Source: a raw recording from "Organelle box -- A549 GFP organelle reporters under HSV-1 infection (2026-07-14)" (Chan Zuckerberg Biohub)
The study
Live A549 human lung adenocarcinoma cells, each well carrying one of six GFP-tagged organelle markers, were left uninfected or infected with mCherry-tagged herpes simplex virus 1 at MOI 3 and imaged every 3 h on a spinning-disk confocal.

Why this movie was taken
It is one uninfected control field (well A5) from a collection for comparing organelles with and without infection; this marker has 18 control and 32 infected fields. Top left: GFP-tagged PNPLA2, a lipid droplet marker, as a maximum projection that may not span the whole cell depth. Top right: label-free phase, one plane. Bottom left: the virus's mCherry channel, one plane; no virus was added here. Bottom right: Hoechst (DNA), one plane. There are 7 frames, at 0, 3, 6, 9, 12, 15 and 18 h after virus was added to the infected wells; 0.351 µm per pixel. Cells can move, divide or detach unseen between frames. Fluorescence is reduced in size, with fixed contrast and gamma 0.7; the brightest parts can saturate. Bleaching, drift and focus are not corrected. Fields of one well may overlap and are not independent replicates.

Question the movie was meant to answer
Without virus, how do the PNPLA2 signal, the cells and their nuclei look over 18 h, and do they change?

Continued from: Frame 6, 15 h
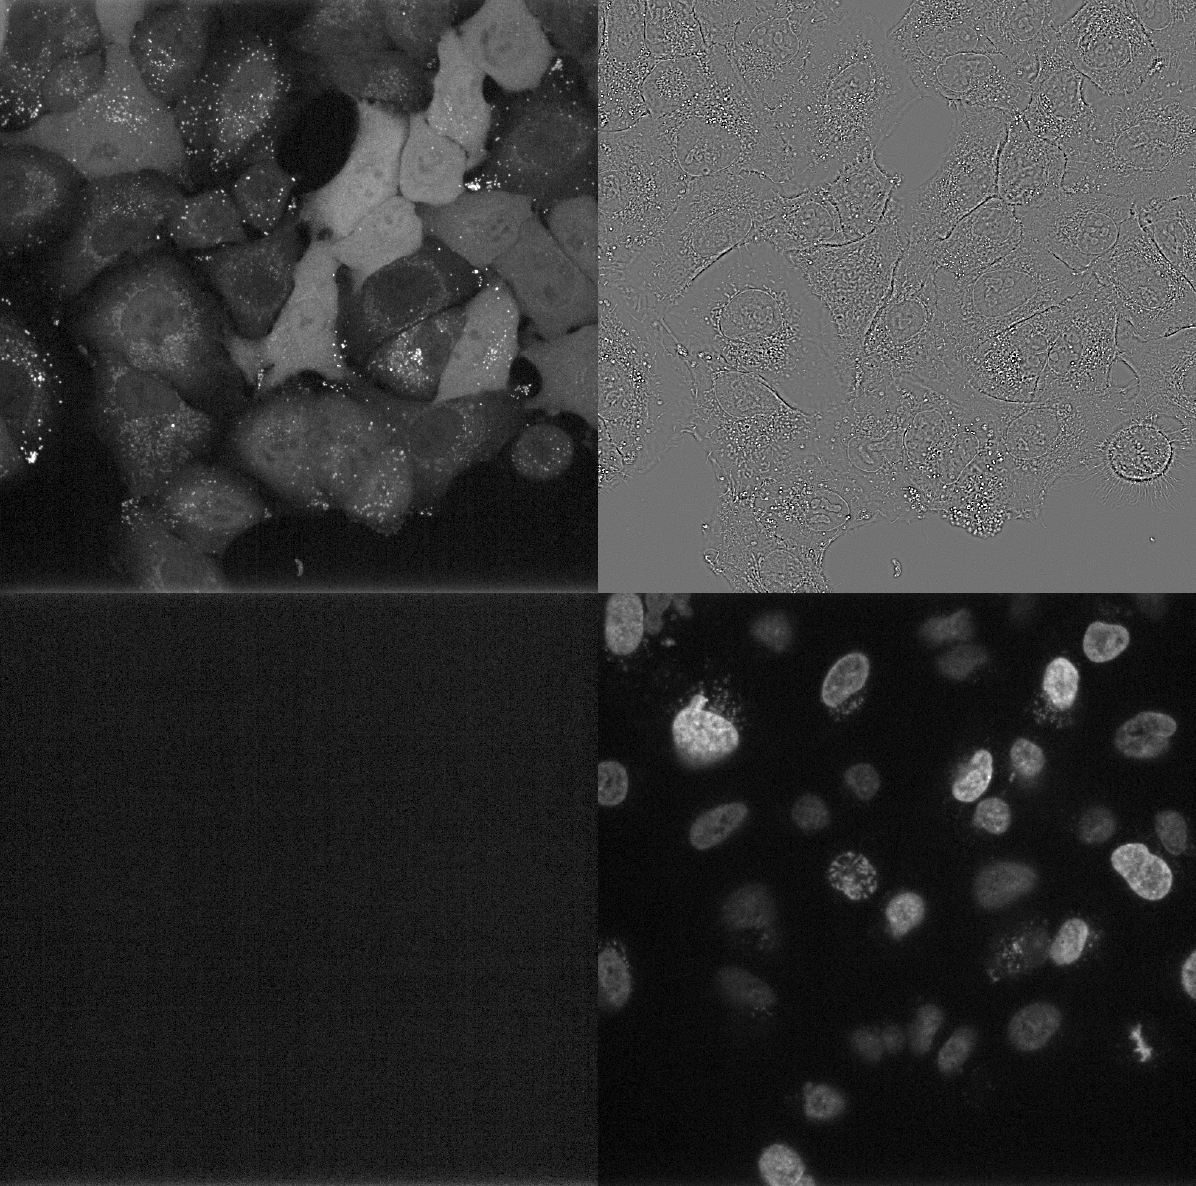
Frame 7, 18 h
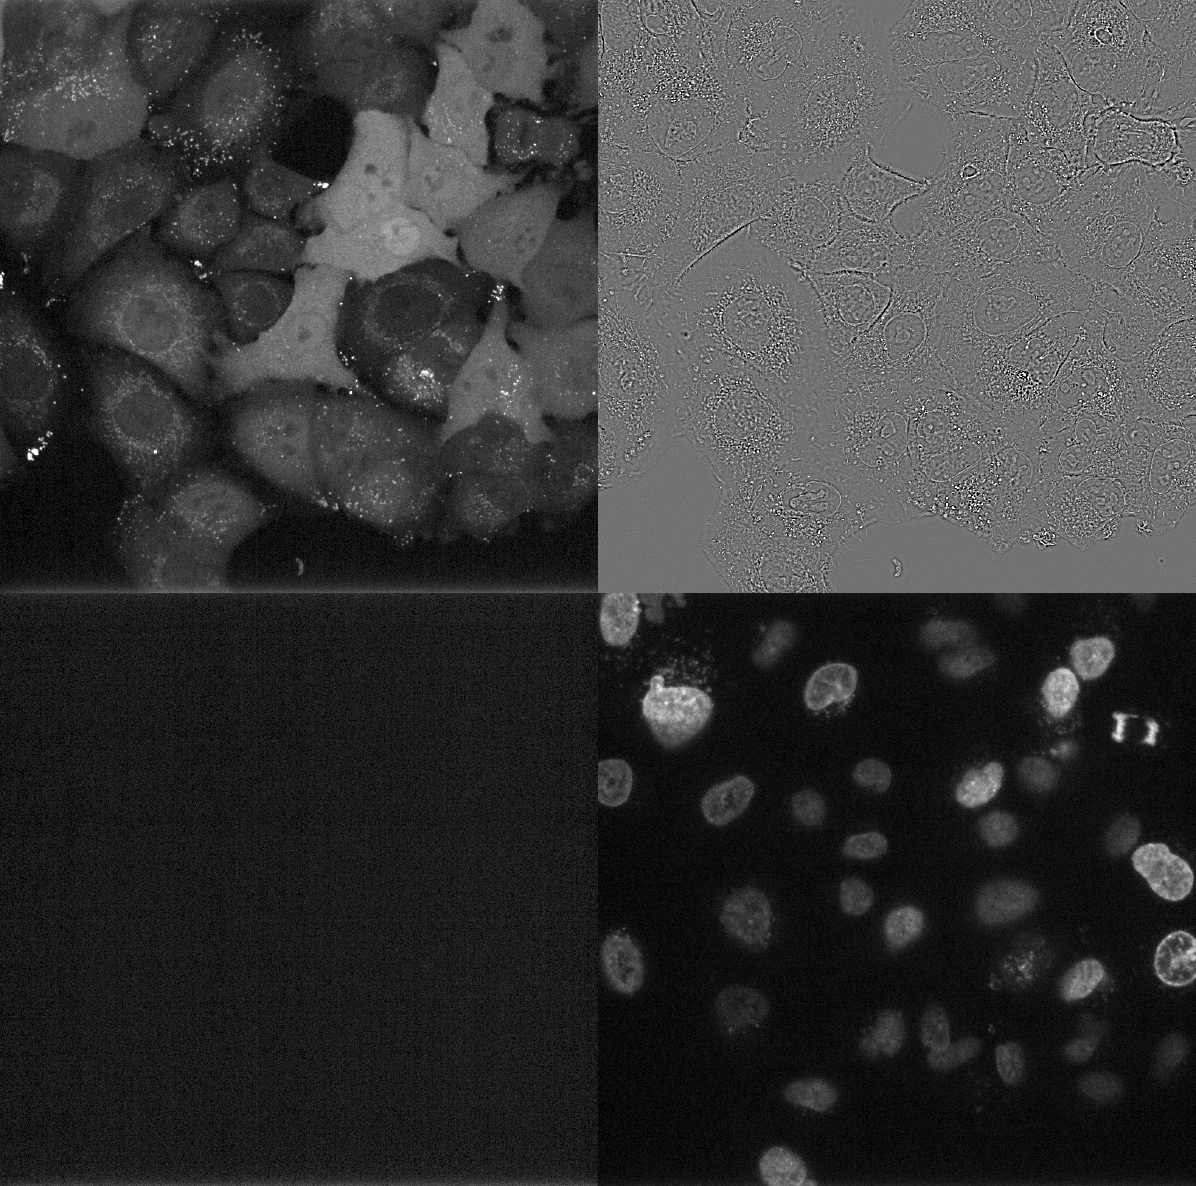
Division continues at the end of the uninfected baseline. Near the upper right, a spread cell with an interphase nucleus at 15 h is now in anaphase. Its sister chromatids form two parallel plates about 12 µm apart inside an elongating cell that still carries lipase puncta. A thin Hoechst strand trails a few micrometres from one plate toward the other but fades before reaching it, so a lagging chromosome arm is more likely than an intact chromatin bridge. The earlier prophase cell is replaced by two small interphase nuclei, and the rounded lower-right cell has probably divided too, its place taken by flattened, puncta-bearing cells. At the right edge, one nucleus shows chromatin concentrated at its rim and in internal strands, possibly early prophase.

The earlier strong expresser's daughters spread out, one with more diffuse lipase signal over its nucleus than in its cytoplasm. Two left-hand cells keep a fine perinuclear lipase network, probably ER or mitochondria. It stands out more now because few bright puncta lie over it, though focus could contribute. Droplet-like puncta persist elsewhere but are sparser and dimmer than at 0 h, so lipase distribution shifts cell by cell without complete loss of the droplet pool. mCherry stays at background.

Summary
A549 cells store triglyceride in lipid droplets, and PNPLA2 starts its breakdown at the droplet surface. The tag reports the lipase's location, not its activity. Throughout, the lipase occupied bright puncta, probably droplets, and a diffuse pool that varied greatly between cells. Puncta per cell area fell by nearly half by 3 h, then changed little to 15 h and ended lower still. The brightest puncta were lost most, while dense clusters persisted in some cells. Total lipase signal stayed within about 10% as the cells spread from just over half of the field to about four-fifths. Some cells carried a thread-like perinuclear network from the start. Meanwhile, the cells migrated into the gaps and divided. A metaphase cell was present at 0 h. At least one lower-edge cell, and probably two, divided unseen between 9 and 12 h. Two metaphases and a probable prophase at 12 h were replaced by apparent daughter pairs at 15 h, when two more cells were in mitosis. An anaphase followed at 18 h. Division, spreading and probably migration into the field crowded the sheet. Condensed Hoechst bodies, seen at 0 h and at 6–12 h, suggested apoptosis, and the main remnant was gone by 15 h.

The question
The movie answers this partly. Without virus, cells remain attached, motile and proliferative, and most nuclei stay intact while moving and changing shape. The 0 and 18 h frames show the closing gaps, and the 12, 15 and 18 h frames show division most clearly. mCherry stays at background throughout. PNPLA2 keeps its punctate and diffuse pools, but puncta become clearly sparser and dimmer, mostly in the first 3 h. Three other uninfected fields, from this well and another, show a similar fall, so it is a shared baseline change that infected wells must be compared against. Focus, cell flattening, bleaching and incomplete projection depth prevent assigning it to lipolysis. Sampling every 3 h gives no droplet turnover rate, and one control field cannot show an effect of infection.

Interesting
1. From about 9 h, the few cells with the strongest diffuse lipase carry the fewest detectable puncta. The pattern is not evident in puncta number at 0 h and is inconsistent in other control fields, so confidence is low. Excess lipase may consume droplets, or diffuse signal may mask them. Co-stain neutral lipid, measure expression per cell, and compare a catalytically dead PNPLA2 or the human-selective inhibitor NG-497. Atglistatin is ineffective against human ATGL (PMC9011347).

2. A Hoechst strand trails from one anaphase plate at 18 h without reaching the other, and a small Hoechst body lies beside a new daughter nucleus at 15 h. A lower-edge cell also carries a second, smaller nuclear body from 0 to at least 12 h, too persistent for a passing overlap. These could reflect chromosome missegregation, although lagging arms, nuclear lobing or a fragment of the dying cell could explain them. Confidence is low. Image H2B and a lamin in z-stacks every few minutes.

3. The perinuclear lipase network, visible in a few cells from 0 h and plain in left-hand cells at 9–18 h, suggests an ER or mitochondrial pool. Delivery of ATGL to droplets requires GBF1 and COPI of the early secretory pathway (PMC3138737), which makes an ER pool plausible. I am fairly sure of the network but unsure of its identity. Test colocalisation with ER and mitochondrial markers, using untagged cells to exclude autofluorescence.

